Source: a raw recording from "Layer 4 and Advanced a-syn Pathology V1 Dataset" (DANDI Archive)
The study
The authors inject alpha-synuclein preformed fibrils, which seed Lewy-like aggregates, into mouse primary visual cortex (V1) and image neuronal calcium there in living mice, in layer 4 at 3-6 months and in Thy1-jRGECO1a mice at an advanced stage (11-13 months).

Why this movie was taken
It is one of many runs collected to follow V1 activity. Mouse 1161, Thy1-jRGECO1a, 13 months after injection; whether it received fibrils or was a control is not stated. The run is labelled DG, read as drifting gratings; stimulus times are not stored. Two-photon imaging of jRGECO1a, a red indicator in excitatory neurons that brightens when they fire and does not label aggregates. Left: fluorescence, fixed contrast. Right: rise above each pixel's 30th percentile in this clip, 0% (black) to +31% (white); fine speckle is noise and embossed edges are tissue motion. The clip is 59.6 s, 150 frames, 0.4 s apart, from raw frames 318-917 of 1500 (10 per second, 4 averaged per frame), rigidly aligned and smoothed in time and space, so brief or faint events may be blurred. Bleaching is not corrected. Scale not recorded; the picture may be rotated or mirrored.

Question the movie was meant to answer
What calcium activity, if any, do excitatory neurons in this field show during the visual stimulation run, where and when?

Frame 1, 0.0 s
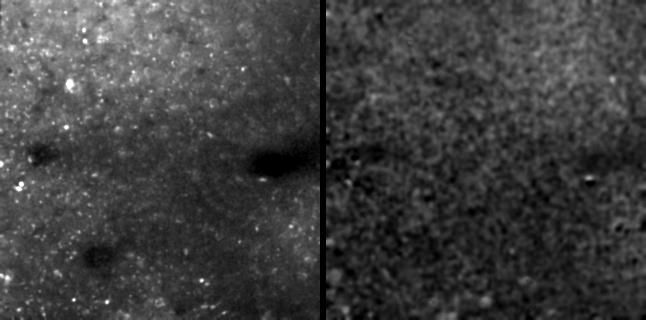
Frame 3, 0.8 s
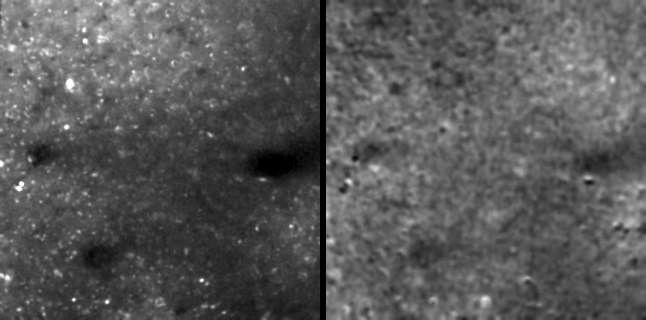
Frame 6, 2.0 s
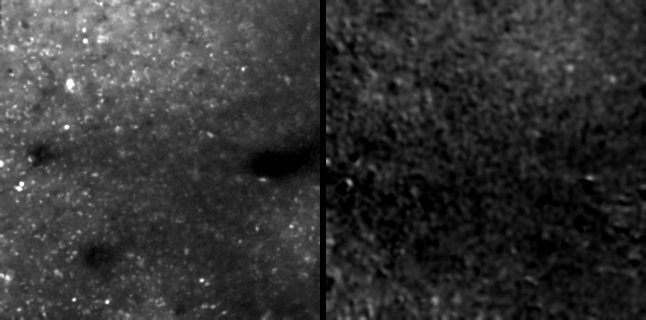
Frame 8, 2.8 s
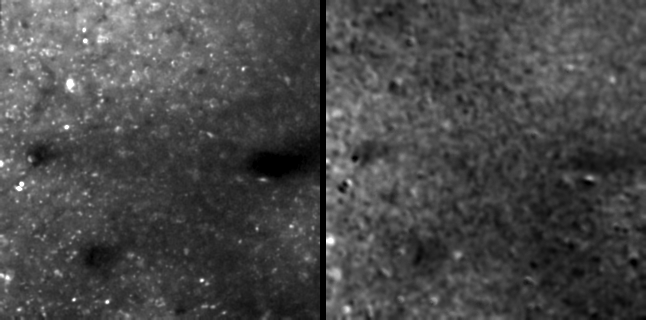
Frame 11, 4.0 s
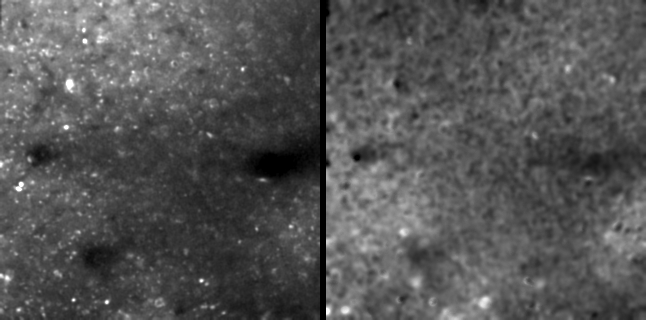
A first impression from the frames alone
On-beat and between-beat calcium rises may be two spatially different response components. The notes call the extra rises irregular. Measured from the preceding 4 s beat, however, they mostly peak mid-cycle: 15.2 s (+2.4), 19.6 (+2.8), 34.4 (+1.6), 39.2 (+2.4), 47.2 (+2.4), 50.8 (+2.0) and 59.2 (+2.4). Most favour the left or lower-left neuropil, while several on-beat rises (8.8, 16.8, 24.8, 44.8 s) favour or start on the right. The long rise from 27.6 to 28.8 s seems to show both parts in order: left and lower tissue first, then upper right at the beat. Inference: each cycle may contain two events, such as grating onset and offset or two screen positions, that drive different local processes or incoming axons. Caveats: a peak separable from both neighbouring beats must fall near mid-cycle anyway, so the spatial contrast is stronger evidence than the phase. The rises at 11.6 s (not left-weighted) and 21.2 and 48.8 s (on-beat, left or lower weighting) are exceptions.

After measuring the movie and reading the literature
Off-beat brain rises look like ongoing activity
In one movie of a mouse's visual cortex, calcium rises between the regular 4-second responses lack those responses' lean to one side of the picture, but background activity not tied to the cycle would produce the same difference, so a second response to the stimulus is not shown.

First, the limits. The decisive tests, against stimulus times and on the full 10 Hz run, could not be made, and the claim rests on 21 scored rises in one movie.

The field has a real rhythm. Mean fluorescence peaks every 4 s (five times neighbouring frequencies), as in 3 of 4 other visual runs and not in this mouse's spontaneous run. That the rhythm is grating-evoked is inferred.

The reader said rises between beats look different in space. Broadly yes: 12 of 13 on-beat rises lean right (mean -0.07), whereas mid-cycle rises do not (mean +0.04; p=0.005). But only 4 of 8 mid-cycle rises lean left, and one on-beat rise (21.2 s) does. 'Less right-weighted' is the accurate wording on this axis. An earlier test of mine gave p=0.0006 because rounding dropped events, including that exception; a check replaces it. Sideways motion does not track the contrast; axial motion is not excluded.

The step to two stimulus components fails here. The folded trace has no significant second bump (9 of 14 cycles, p=0.31), off-beat events are no more frequent than expected (6 versus 5.9), and the cycle-averaged mid-cycle map leans right (-0.13), not left. It is not distinguishable from the on-beat map (p=0.65), and left-specific signal is not locked (p=0.25).

Keeping one locked pulse and sliding everything else in time destroys mid-cycle locking but keeps spatial structure. It reproduces both the number of mid-cycle rises (7.4 versus 8) and the left/right difference (0.128 versus 0.111, p=0.74), under every setting tried (p 0.19-0.85). Locked activity leans right (-0.109); residual rises do not (+0.016±0.022 SEM). Residual rises are seen alone only between beats, so they look like a mid-cycle class. Two patterns are seen; evoked versus ongoing is the inference, and their cause is untested.

This shows a second component is unnecessary, not absent: a locked 3% bump would always be found, a 2% bump a quarter of the time. Mouse 1159 has a nominal mid-cycle bump (12 of 14 cycles, p=0.016; 0.08 after correction for five movies), and mid-cycle maps differ from beat maps in 1159 and 1166. Yet the beat's own decay map also differs slightly in both, so response kinetics contribute.

The nearest opened paper, PMC5519560, already describes reliable grating responses and coherent stimulus-independent fluctuations in V1 neuropil. What remains new is a left/right difference between them in one field. No source paper was found. Treatment is unknown, so nothing here bears on synuclein.

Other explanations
1) Weak second locked component with its own map (offset, second position): about 12%. For: 0.5 Hz power; 1159 bump and map difference; 1166 map difference. Against: here no folded bump (9 of 14 cycles, p=0.31), no mid/on map difference (p=0.63-0.65), split-half mid/on correlation 0.67 versus 0.61 expected if identical, and the cycle-averaged mid map leans RIGHT (-0.13).
2) Grating direction or position differing by trial: about 9%; untestable without the schedule.
3) Motion/focus: about 4%. Brightness versus y/x shift r=-0.07/-0.15, left-right signal versus shifts 0.06-0.08 and image match -0.07. Against me: brightness itself correlates with image match (-0.36) and sharpness (-0.44), which may follow from diffuse brightening or from axial motion; the latter is not excluded.
4) Screen light leak: raw rise is 4.6 units in dark vessel pixels and 8.4 in mid-bright tissue, so not uniform light alone, but a partial uniform offset is not excluded; it would be locked and could shape the on-beat map.

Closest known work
Nearest, opened (passages): PMC5519560, two-photon neuropil in mouse V1 with moving gratings. Same: reliable visual neuropil response plus coherent stimulus-independent fluctuations. Differs: OGB/GCaMP6s, no comparison of wide-field maps of locked and unlocked activity. Left as new: only that the two differ in left/right weight in this one field. PMC9072422 (opened, passages): ON/OFF domains in mouse V1; basis for an onset/offset reading, but sparse noise and cell kernels. PMC8643497 (opened, passages): PFF mice have more spontaneous activity and synchrony in somatosensory L2/3; this mouse's treatment is unknown. PMC7728401 (abstract only): statistical separation of evoked and spontaneous activity, including mouse visual cortex. PMC6181368 (abstract only): the mouse line.

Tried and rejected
Spectrum, fold, lag; SVD (PC1 86%; spatial PC2/PC3 fold p=0.09/0.10); motion, sharpness and light-leak tests; phase-scrambled and time-shifted surrogates, injected-bump control; residual left-minus-right fold; five other movies. A check event classes superseded by a check. A check results that went the other way: 1159 event count exceeded its null (p=0) and LL/UR too, but only 161 of 800 shifts were usable; 1226 left/right p=0.016 with 2 events. A check: 1166 on/mid left-right CI (-0.774 to -0.016) and 1159 (-0.146 to -0.024) exclude zero. All clips are 4-frame averages with 1-2-1 time smoothing and 40% of the run: events within about 1 s merge, and only events separable from both beats can be called mid-cycle. This excerpting and averaging can produce the apparent mid-cycle class; it cannot by itself produce the left/right contrast.

